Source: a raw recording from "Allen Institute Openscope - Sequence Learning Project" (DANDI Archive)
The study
Head-fixed mice on a running wheel passively watch three 2 s greyscale natural movie clips (A, B, C) while two-photon microscopy images four visual cortical areas at two depths each. Random-order sessions come before and after training on the fixed sequence A-B-C. The study asks whether neurons come to predict a learned sequence, and whether several areas share this.

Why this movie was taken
It is one unselected excerpt of many, and may be uneventful. It shows a random-order session (3 earlier training sessions on record), 35 min in: awake male mouse 683238, Cux2-CreERT2;Camk2a-tTA;Ai93, lateromedial visual cortex (LM), 275 µm deep. GCaMP6f in upper-layer excitatory neurons brightens when a cell fires. Left: fluorescence. Right: same field as dF/F against each pixel's clip median, 0% black to +55% white; steady brightness is therefore hidden. Flickering speckle is noise. 142 frames over 59.32 s, about 0.42 s apart, each averaging 4 raw frames; smoothed, motion-corrected; 1.19 µm pixels. Onsets (s): B -1.2; A 0.8, 2.8, 4.8; B 6.8; grey 8.8; A 10.8; grey 12.8; C 14.8; B 16.8; A 18.8, 20.8; C 22.8; grey 24.8; C 26.8; B 28.8; grey 30.8, 32.8; C 34.8; A 36.8, 38.8; C 40.8, 42.8; B 44.8, 46.8; A 48.8; C 50.8; grey 52.8; C 54.8; grey 56.8, 58.8. Running speed: 0 throughout.

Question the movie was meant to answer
Which cells, if any, change brightness, when, and is this related to particular clips or grey screen?

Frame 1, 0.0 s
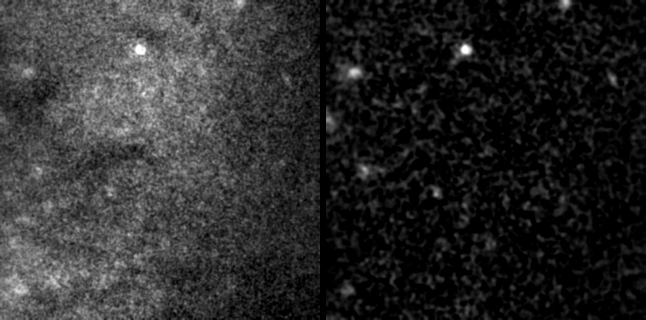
This is a sheet of excitatory neurons about 275 µm deep in LM, a higher visual area that receives much of its input from primary visual cortex. When one of these cells spikes, calcium enters through voltage-gated channels and binds GCaMP6f, which brightens within tens of milliseconds and fades over several hundred. Each flash therefore stands for recent firing, probably often a short burst, because single spikes would be hard to detect in this noise. Upper-layer cells usually fire sparsely, held down by local inhibition that the label does not show. Clips and grey screens now arrive in random order, so repeats can test whether a cell follows one clip's content, but three training sessions may already have shaped its responses.

The mouse is still, and clip B has been running for 1.2 s. The network is sparsely active: one compact cell fires strongly, well above its own median, with weaker activity in a cell beside a dark patch, another at the field's edge and a few fainter spots. Most of the tissue stays near baseline. The dark patch and curved band are probably blood vessels, which lack indicator and shade the tissue beneath. One moment cannot show whether B drives these cells or their firing is spontaneous; later B presentations can.

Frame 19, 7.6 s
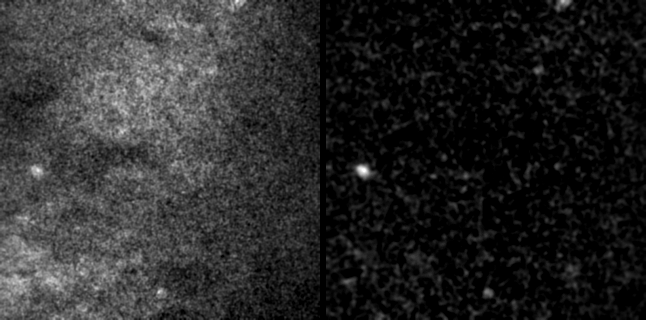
The active set turns over within seconds: the tissue stays sparsely active, with different cells taking turns instead of one group firing together. The cell that fired strongly during the first B fades unevenly over about three seconds and is near baseline only by the middle of the second A. GCaMP6f alone would clear sooner, so this cell probably kept firing at a falling rate. Across the three A clips the activity is scattered: a cell at the lower-left margin brightens in the second, two different cells brighten early and late in the third, and a cell just below the dark band fires strongly as that clip ends. The cell cut by the upper edge brightens during both A and B, so it shows no clear preference.

With B back for 0.8 s, a cell below the dark patch fires strongly. It was also lit 1.2 to 1.6 s into the first B, faded through the next A and was quiet in the later ones, which makes it a candidate for B content. The earlier strong cell is silent so far, though B has not yet reached the moment at which that cell was seen firing. Two presentations cannot rule out spontaneous firing.

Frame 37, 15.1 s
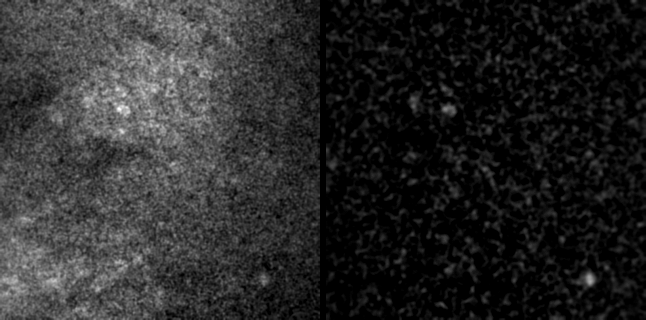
Grey screen does not silence this patch of LM: cells go on firing without a movie, so a flash during a clip need not be caused by it. The candidate B cell below the dark patch returns to baseline by the end of B, consistent with a brief burst cleared within about a second. Nearly the whole field is quiet then, so B shows no lasting response from the cell that was strong during the first B.

About 1.3 s into grey, two other cells fire. One is silent 0.6 s into A. The other, in the upper field, falls almost to baseline as A begins, then fires again and harder, peaking 1.0 s into the clip and fading by its end. Its second burst could be driven by A, but its firing in grey shows that it can also burst without a movie. Three further sites are active in the next grey, two of them already faintly lit at the end of A. With C on for only 0.3 s, a lower-field cell and a weaker one in the upper field are lit. Probably much of this is spontaneous, although delayed responses to clip offset remain possible.

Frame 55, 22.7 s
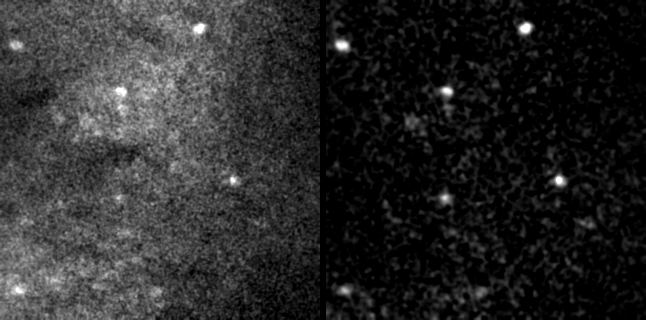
A few neurons repeat at the end of two back-to-back A clips, although most of the active set still changes between showings. During C the two early cells dim, and the upper-field cell that peaked 1.0 s into the last A fires strongly again from 0.8 to 1.6 s into C, so it follows neither clip alone. At 0.9 s into B the sheet is nearly silent: no cell repeats the strong response seen 0.8 s into the previous B, which weakens the B candidate below the dark patch.

Another cell near the top is already bright as A begins, having started in late B. It is dark again 1.4 s into that A, then fires harder from the clip's end into the next A, joined by an upper-central cell. Cells at the upper-left margin, near the centre and in the lower field light together at the end of the first A, fade, and do so again at the end of the second, when a right-of-centre cell builds up beside them. Shared drive from late A content would produce this, but none of these three repeaters fired late in the four earlier A clips, so a brief rise in shared excitability that recurred by chance is equally plausible.

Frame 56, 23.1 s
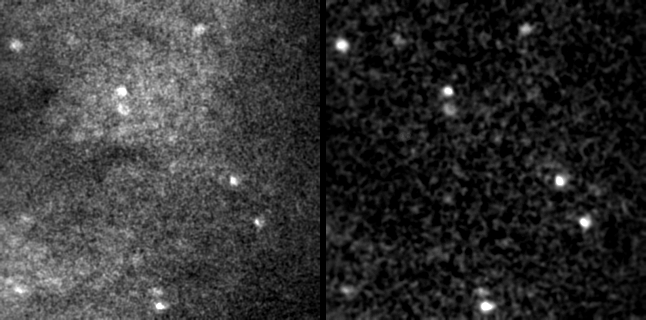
The active set is partly handed over as A gives way to C, while the sheet as a whole becomes more active. The diffuse signal between cells steps up across the switch, as expected if many labelled dendrites and axons are engaged; it was also raised early in the previous C. The top cell and the central cell lose most of their signal within 0.4 s, as expected if they stopped bursting and GCaMP6f is releasing calcium. The upper-left, upper-central and right-of-centre cells stay bright across the switch, so the build-up of late A outlasts the clip, through continued firing or slow indicator decay.

With C on for 0.3 s, a cell near the lower edge goes from baseline to strong signal, fast enough for a response to C's onset. The cell on the lower right also jumps, but a faint glow there in the previous sample suggests its firing began around or before the switch. A neighbour just below the upper-central cell brightens modestly as a ring, probably cytoplasm around an indicator-poor nucleus. The lower-edge cell is the better C candidate, though a coincidental burst is equally possible; C at 26.8 s can test it.

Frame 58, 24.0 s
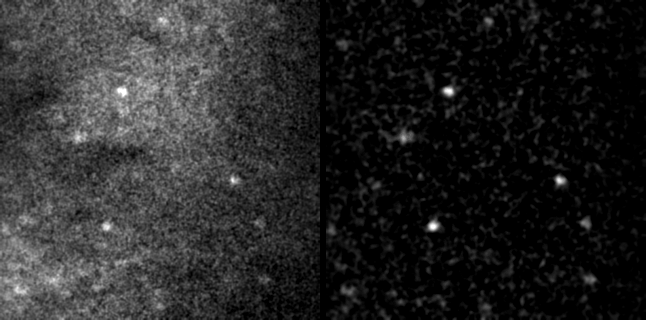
The sheet hands over activity again as C runs, and the cells' differing decays help separate ongoing firing from slow calcium clearance. The lower-edge C candidate fades from strong signal to near baseline between 0.3 and 1.2 s into the clip, as expected after a short burst; its brevity fits an onset response but does not prove one. The lower-right and upper-left cells also fade, and the faint ring-shaped neighbour is almost gone within 0.4 s.

The upper-central and right-of-centre cells stay bright, dimming only modestly. Since other cells lose most of their signal in this time, these two probably kept spiking into C, so indicator decay alone is a less likely explanation for their persistence.

A cell in the lower left-central field starts brightening by 0.8 s into C and is stronger at 1.2 s, suggesting continued firing; a weaker cell beside the central dark band joins it. Both could follow later C content or fire spontaneously.

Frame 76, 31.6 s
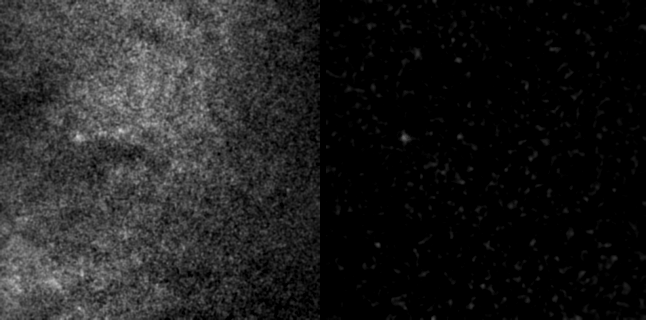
A few neurons are now active again and again across several stimuli, with little regard to the movie, until nearly the whole sheet falls quiet. The upper-central cell does not hold one long burst: it dims around each of the next three switches (into grey, C and B) and is bright again 0.4 to 0.6 s later. GCaMP6f would clear within about a second, so each recovery means fresh firing. Because it recovers even in grey, one clip's content cannot explain it; the timing could reflect any stimulus change, or be chance.

In the lower field, the cell that rose late in C is dark 0.4 s into grey while a separate neighbour flashes strongly, dims, then brightens again in C. The first cell stays dark through this C, weakening its link to C content. The lower-edge C candidate does not repeat either.

The right-of-centre and upper-left cells brighten again late in C, before B starts, and the former goes on to peak in early B. At 0.8 s into grey only a faint cell beside the dark band remains. Grey earlier allowed firing, so this lull may reflect lower network excitability; slight axial movement could also dim the field.

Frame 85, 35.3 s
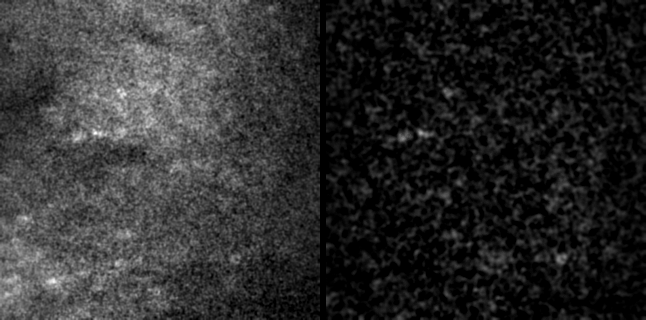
The lull ends while the screen is still grey, so grey alone did not silence this sheet. By 32.8 s the diffuse signal between cells has risen along with the first new flashes. This fits recovering activity in the surrounding neuropil, though a return from a small axial shift could do the same.

Cells then take turns in darkness of visual content. A lower-edge cell fires strongly as the second grey begins and is at baseline 0.9 s later, when a cell at the top right margin and one right of centre are lit. The right-hand cell fades first and the margin cell is nearly gone by 34.5 s, as expected if separate bursts end and calcium clears. The cell beside the dark band waxes and wanes throughout grey, so its firing is probably spontaneous.

At 0.5 s into C, its immediate neighbour is newly lit, with weaker cells in the upper-central and lower-right field. The neighbour could be responding to C, but no strong lower-edge response appears, further weakening that C candidate.

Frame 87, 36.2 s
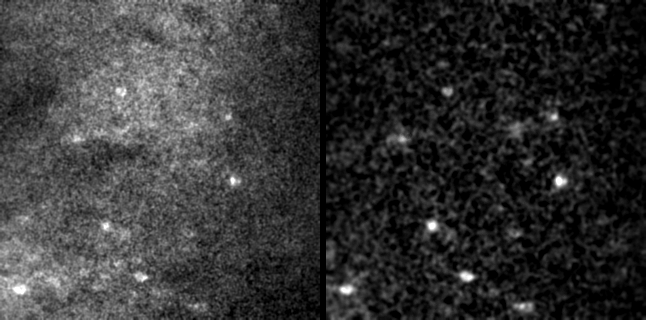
Several scattered cells fire almost together midway through C, a sharper recruitment than the mostly one-by-one turnover in the preceding grey. The diffuse signal between them climbs to its highest level so far, so the tissue as a whole is more active, not just the visible cell bodies. By 1.0 s into the clip, two adjacent lower-left-central cells are modestly lit. By 1.4 s the smaller one is strong while its partner has nearly faded, so neighbours are not locked to the same firing pattern. A right-hand cell, the one that stayed bright into the C at 22.8 s, rises from faint to strong, and two lower-field cells jump from near baseline within 0.4 s, as expected from fresh bursts. Weaker cells join at the right and lower edge.

Other cells drop out: an upper-field cell flashes and is gone 0.4 s later, and the neighbour beside the dark band fades before the burst, so any C response there was brief.

The smaller lower-left-central cell is the one that peaked 1.2 s into C at 22.8 s, so it has now fired at nearly the same point in two of four C clips and regains some standing as a C candidate. Shared content drive could align these bursts, but so could a spontaneous rise in excitability.

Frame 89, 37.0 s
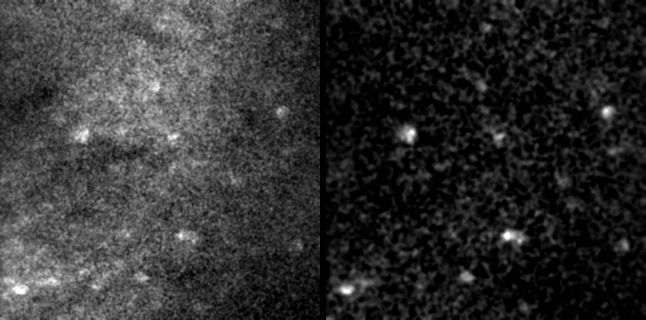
The cells that fired together midway through C drop out at different times, so their recruitment was brief and they share no common firing duration. The smaller lower-left-central cell, the revived C candidate, goes from strong to baseline within 0.4 s, as expected after one short burst. The right-hand cell takes about 0.8 s to fade. One lower-field cell brightens further late in C, then loses most of its signal by 0.2 s into A, while the lower-left corner cell stays bright in every sample and so probably keeps firing.

Other cells replace them. A lower-central cell rises sharply late in C and stays lit into A beside a weaker neighbour, and signal above the dark band builds from faint to strong across the switch. Both began before A, so A did not start them. The upper-right cell, new at 0.2 s into A, could be responding to its onset, but a chance burst is equally plausible; A at 38.8 s can test it.

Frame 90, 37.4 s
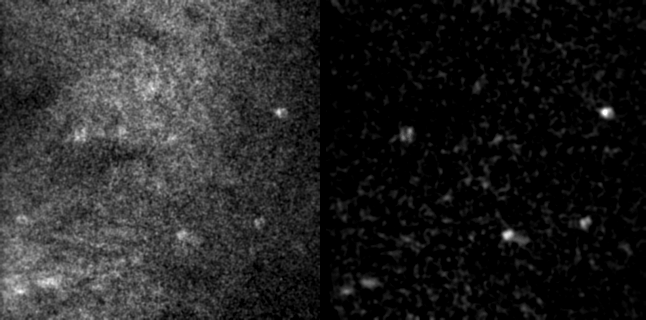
The sheet as a whole quietens early in A, while a very few cells brighten. The diffuse signal between cells falls steeply by 0.6 s, and it was also low at this stage of all six earlier A clips, so this drop probably belongs to the response to A, with less drive reaching the neuropil; chance axial shifts would not be expected to follow the clip. The upper-right cell, lit at 0.2 s, is still bright 0.6 s into A, so it probably kept firing after onset. A cell on the lower right goes from near baseline to clearly lit in the same 0.4 s, at a delay that would suit visual drive. Both are now A candidates, though independent spontaneous bursts would look the same.

The lower-central cell stays strong across the switch, while the cell above the dark band dims to a patchy ring, as expected when firing slows and calcium clears. The lower-left corner cell finally loses most of its signal as its neighbour brightens modestly, and the lower-field cell left from C reaches baseline.

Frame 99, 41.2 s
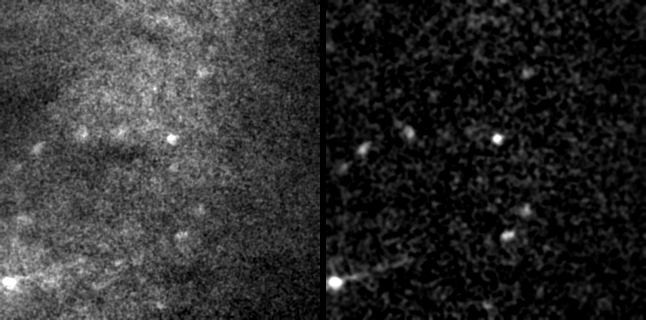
The same clip again recruits a different set of cells on its repeat, so the two A candidates lose support. The lower-right cell peaks 1.1 s into A as the upper-right cell fades, and both are at baseline by the end of that clip. Neither is lit 0.7 s into the next A, when a cell just beyond the right end of the dark band and several weaker ones are.

That band-end cell flares early in A, dims, strengthens again, nearly vanishes late in the clip, then returns brightly 0.4 s into C. The cell above the left end of the band and the lower-central cell dip and recover with it. The diffuse signal also recovers as C begins, as it did early in each earlier C, so shared visual drive is one explanation; a lull that ended by chance is another. A neighbouring cell that brightens during the dip argues against a uniform loss of focus.

By 0.4 s into C, a cell at the lower-left margin surges, having been barely lit in late A. A thin process leading from it lights too, probably a dendrite where back-propagating spikes admit calcium, suggesting a strong burst. Two left-hand cells are lit as well, but one was already strong in the sample at the switch, so C may not have started it; C at 42.8 s can test all three.

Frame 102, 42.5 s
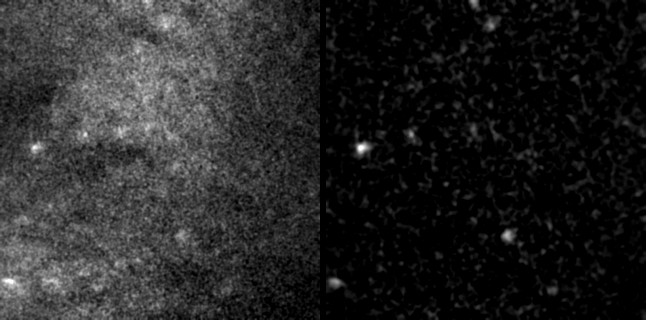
Activity becomes concentrated in fewer cells as C runs, and the early ones switch off at their own pace. The lower-left margin cell stays very bright to 0.9 s into C, then falls to a faint glow by 1.7 s, as expected when a strong burst ends and calcium clears. Its process is already dark at 0.9 s; thin dendrites usually clear calcium faster than the cell body because they have more membrane for their volume, though the weaker signal there would also reach the noise sooner. The cell beyond the right end of the dark band collapses between 0.9 and 1.3 s.

One left-hand cell does the reverse: modestly lit early, it strengthens sharply by 1.3 s and remains bright, so it probably fired again mid-clip. The cell to its right, nearer the dark band, fades, while the lower-central cell persists. Two cells near the top emerge by 1.7 s. The diffuse signal falls, probably from quieter neuropil, though a small axial shift could contribute. The C repeat, 0.3 s away, can test these timings.

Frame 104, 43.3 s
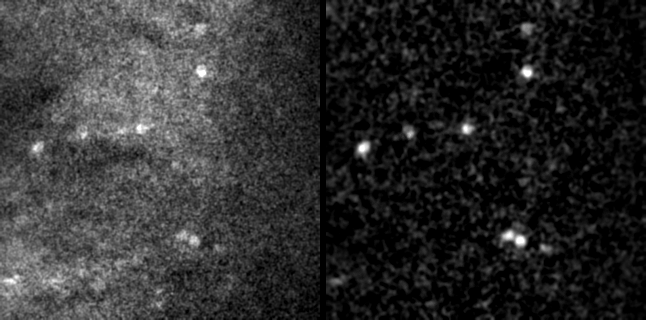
Several cells fire within the first half second of the repeated C, but the cell that led the previous C does not join them. At 0.1 s into the clip few cells are lit. By 0.5 s, an upper-field cell, the immediate neighbour of the lower-central cell, and a cell above the right end of the dark band have gone from near baseline to strong signal, a delay that would suit visual drive. None of the three fired in the C just before. Weaker cells appear near the top and in the lower right.

The lower-left margin cell, which surged at 0.4 s in the last C, only fades further, so its link to C weakens. The left-hand cell was bright before onset, which makes it a poor test, and its partner stays modest.

The lower-central cell dips at the switch and recovers by 0.5 s, much as it did at the last C onset. The diffuse signal rises too, as it has early in every C so far. So C's onset may raise activity across the sheet each time while the cells that fire visibly differ; the left-hand cell brightens before the recovery, which argues against a uniform focus change.

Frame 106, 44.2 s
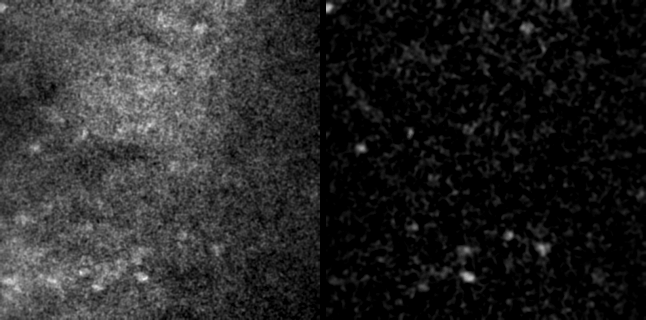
Most of the early responders stop firing by mid-clip and a few lower-field cells take over, so activity thins while C still plays. The upper-field cell, strong at 0.5 s, loses most of its signal within 0.4 s, as expected after a short burst. The lower-central pair fades more gradually, leaving only its left-hand member weakly lit, and the cell above the right end of the dark band nears baseline.

The far-left cell strengthened sharply by 1.3 s in the previous C, but now dims steadily to 1.4 s, so that mid-clip rise does not repeat and is poor evidence of content drive. The smaller lower-left-central cell, the C candidate from 24.0 and 36.2 s, stays dark here as it did in the last C, and so loses support; a different cell to its left is only modestly lit.

By 1.0 s a cell near the lower edge has jumped from baseline to strong. The same cell burst from 1.4 s into the C at 34.8 s but not in the C between, so it is a weak candidate for mid-C content. It dims by 1.4 s, when a cell just above it appears. Chance bursts fit equally well.

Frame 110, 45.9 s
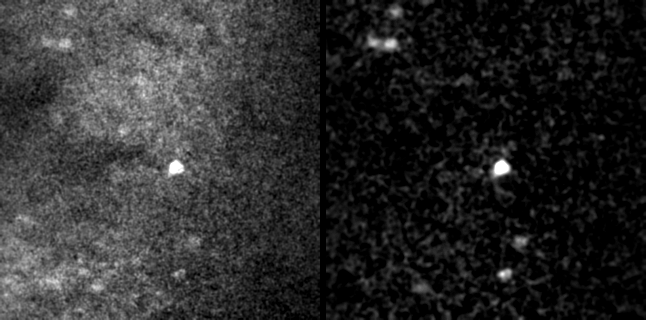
The sheet goes almost silent as C gives way to B, then recruits a few cells in turn, ending with a strong burst near its centre. By late C, only a lower-edge cell stands out. It stays lit 1.1 s into B, so B did not start it and it probably kept firing.

Nearly everything else is at baseline 0.2 s into B. By 0.6 s, a cell near the upper-left edge is strong and a lower-field cell, the neighbour of the lower-central cell that fired early in the last C, lights again, at delays that would suit visual drive. The former then fades as two adjacent cells below it strengthen, while the central cell jumps from barely lit to the brightest in the field within 0.4 s, as expected from many closely spaced spikes.

That central burst comes at about the same point in B as the strong cell in the opening B, but it is a different cell: the opening cell lies well away in the upper field and stays dark here, and the central cell was at baseline in all earlier B clips. So this is not a repeat; the B at 46.8 s can test it. Diffuse signal rises slightly alongside, which a focus change alone could not reconcile with such a local surge.

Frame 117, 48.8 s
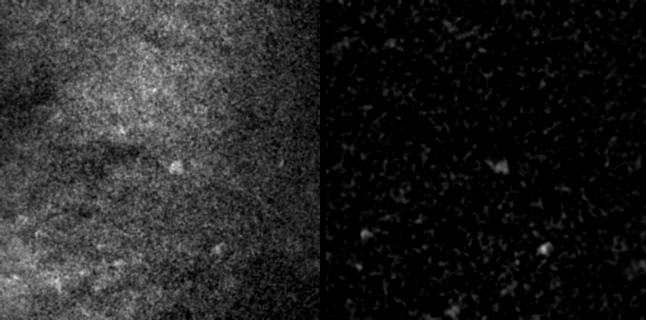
The central neuron fires through both of these B clips, but as nearly continuous activity more than as two clip-locked bursts. Once lit 1.1 s into the first B, it stays very bright to that clip's end, loses only about a quarter of its signal by 0.3 s into the next, and is back at full strength by 0.7 s. GCaMP6f would have cleared over this time, so it kept firing, with a short slackening around the switch. Its recovery comes earlier in the second B than its start did in the first, so the two do not mark the same moment of content.

The neuron was at baseline throughout the earlier B clips, so a B response would have to be new or depend on state; slow spontaneous bursting that happened to span two B clips fits as well. Its fall by about half as A begins would suit either.

Its neighbours do not repeat. The upper-left pair fades, one cell after the other, and a left-margin cell flares late in the first B and is nearly dark by early in the second. A lower-right cell, already lit during the second B, is bright as A begins, so A did not start it.

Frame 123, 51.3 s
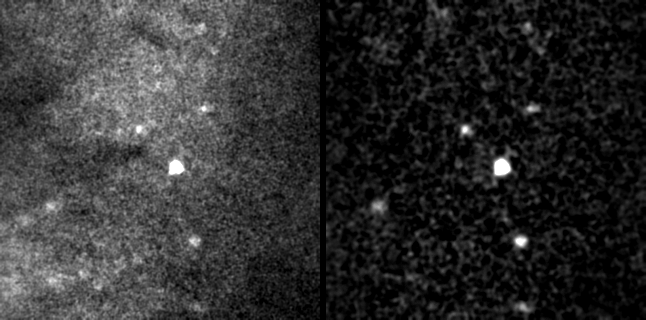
The central neuron now fires as hard during C as it did during B, so any B preference loses its support. It fades through A, as expected when bursting stops and calcium clears, and most of the sheet falls quiet. Only the upper-right and lower-left corner cells flare late in that clip.

At 0.1 s into C the central cell is faintly lit, and by 0.5 s it is the brightest cell in the field. The cell above the right end of the dark band, the neighbour of the lower-central cell and a left-hand cell rise with it. The diffuse signal has recovered too, as it has early in every C so far, and it did so before this surge, so a change of focus alone is a poor explanation.

The band cell and the lower-central neighbour are the same two that rose 0.5 s into the C at 42.8 s. They were at baseline in the five C clips before that, so shared C drive would have to depend on network state; a chance pairing remains possible. The central cell was dark in all earlier C clips, so it does not belong to a fixed C response. C at 54.8 s can test this.

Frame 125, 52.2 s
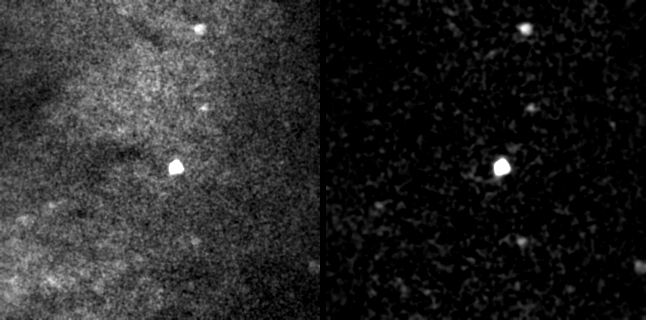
The early responders to C separate quickly, leaving the central neuron as the main sustained source of calcium. It stays at the top of the display range from 0.5 to 1.4 s into the clip. Since GCaMP6f would be clearing by then, it probably kept spiking, though a large burst decaying above the display ceiling could hide some decline.

The cells that rose with it do not share that duration. The cell above the right end of the dark band loses most of its signal within 0.4 s, the left-hand cell about half, and the lower-central one fades more slowly. If C's onset drove them together, that drive was brief in most of them.

Others follow in turn: the upper-right cell that flared late in A peaks 0.9 s into C and then fades, a cell near the top jumps by 0.9 s and holds, and one at the lower-right margin appears by 1.4 s. Diffuse signal falls again, from quieter neuropil or a small axial shift, but the steady top cell argues against uniform defocus.

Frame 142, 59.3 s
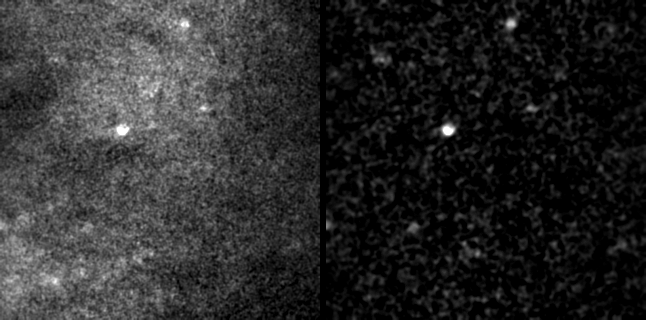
The direct test goes against C driving the central neuron: 0.7 s into this C it is near baseline, though it was at its brightest early in the last C. It had stayed bright 0.6 s into the preceding grey and was only faintly lit by its end, as expected when a long burst stops and calcium clears. None of its early-C partners is clearly lit either, so that pairing loses support, and the diffuse signal rises less than in any other C.

Strong bursts come in both grey and C. The left-hand cell flares 0.6 s into grey, then the top cell strengthens as an upper-left cell lights; both fade in C. At 1.2 s into C an immediate neighbour of the earlier right-of-centre cell, quiet in the other C clips, bursts hard and loses half its signal within 0.4 s. In the grey that follows, the upper-right cell and a lower-edge cell fire strongly from 0.4 s, and as the last grey begins a cell just above the dark band bursts beside a weaker neighbour of the top cell.

Across the excerpt, no single cell follows one clip reliably. The diffuse signal does better: it ran low early in all nine A clips and high early in all eight C clips. So the sheet as a whole probably receives clip-dependent drive, while which cells visibly burst varies from showing to showing.

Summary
Upper-layer excitatory neurons in LM fire sparsely. Spikes admit calcium, GCaMP6f brightens, and the signal fades as calcium is cleared. At most moments a few cells were active against a quiet sheet, and the active set turned over within seconds. Most bursts faded within about a second. Some cells stayed active for several seconds: a central cell through most of 45.9 to 48.4 s and again 51.3 to 53.4 s, and an upper-central cell that fired repeatedly from 21.0 to 30.3 s, dimming around each stimulus switch and recovering within about half a second.

Scattered cells sometimes brightened together, as in late A (20.6 and 22.7 s), mid-C (36.2 s) and early C (43.3, 51.3 s). The sheet was quietest early in the A that began at 18.8 s and in grey at 31.6 s. Firing resumed during grey by 32.8 s, and the movie ends with a strong burst above the dark band in grey (59.3 s).

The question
The movie answers this partly. Many cells clearly change brightness, but no single cell reliably follows one clip. The strong cell at 0.0 s in B did not repeat in later B clips. The two A candidates at 37.4 s were dark in the next A (39.5 s). The central cell fired through two B clips (45.9 to 48.4 s) after being silent in all earlier ones, then equally strongly in C (51.3 s), and was near baseline in the next C (55.5 s). Grey neither silenced the cells (34.5, 57.2, 59.3 s) nor consistently drove them.

The sheet as a whole does follow the clips. The diffuse signal between cells was below its running level 0.3 to 0.9 s into all nine A clips and above it in all eight C clips. Clip and time within it explain 38% of its variance, against about 12% when the order is shuffled. New bursts were also about twice as frequent in the first second of C (1.8 per sample) as in that of the other stimuli (about 1.0). A later session of the same mouse also showed a raised diffuse signal and more bursts in early C; its A dip came later in the clip. So the firing is not simply spontaneous: clip-dependent drive probably reaches the network, while the cells that visibly burst vary. Screen light reaching the detector could add to the diffuse change but would not explain the extra bursts. Few repeats leave weak single-cell tuning untested, and one excerpt cannot show learning or prediction.

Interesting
1. The pooled neuropil signal was tied to the clips while single cells were not. In V1, neuropil responses to gratings are likewise more reliable than those of neighbouring cells [PMC5519560], as expected when many dendrites and axons are averaged. Single cells may also look less reliable than they are, since under typical population imaging fewer than about 10% of isolated spikes are detected [PMC8060029]. Confidence is moderate. Longer recordings with a shuttered screen as a light-leak control would test it.

2. Burst duration differs greatly between cells. At 24.0 s some cells had faded while the upper-central and right-of-centre cells persisted. This could reflect different intrinsic excitability or recurrent input. Confidence is moderate, because bright signals above the display ceiling can hide decay. Spike inference on unclipped full-rate traces, with targeted recordings, would test it.

3. Small groups repeated together at the same point of a clip, but only in nearby showings: three cells at the end of two successive A clips (20.6, 22.7 s), and a cell above the right end of the dark band with a lower-central one 0.5 s into two C clips (43.3, 51.3 s), not in the other showings. They could share clip input that is effective only in some network states. Confidence is low, since many cells were examined. Correlations across many trials, compared with shuffled trials, would test it.

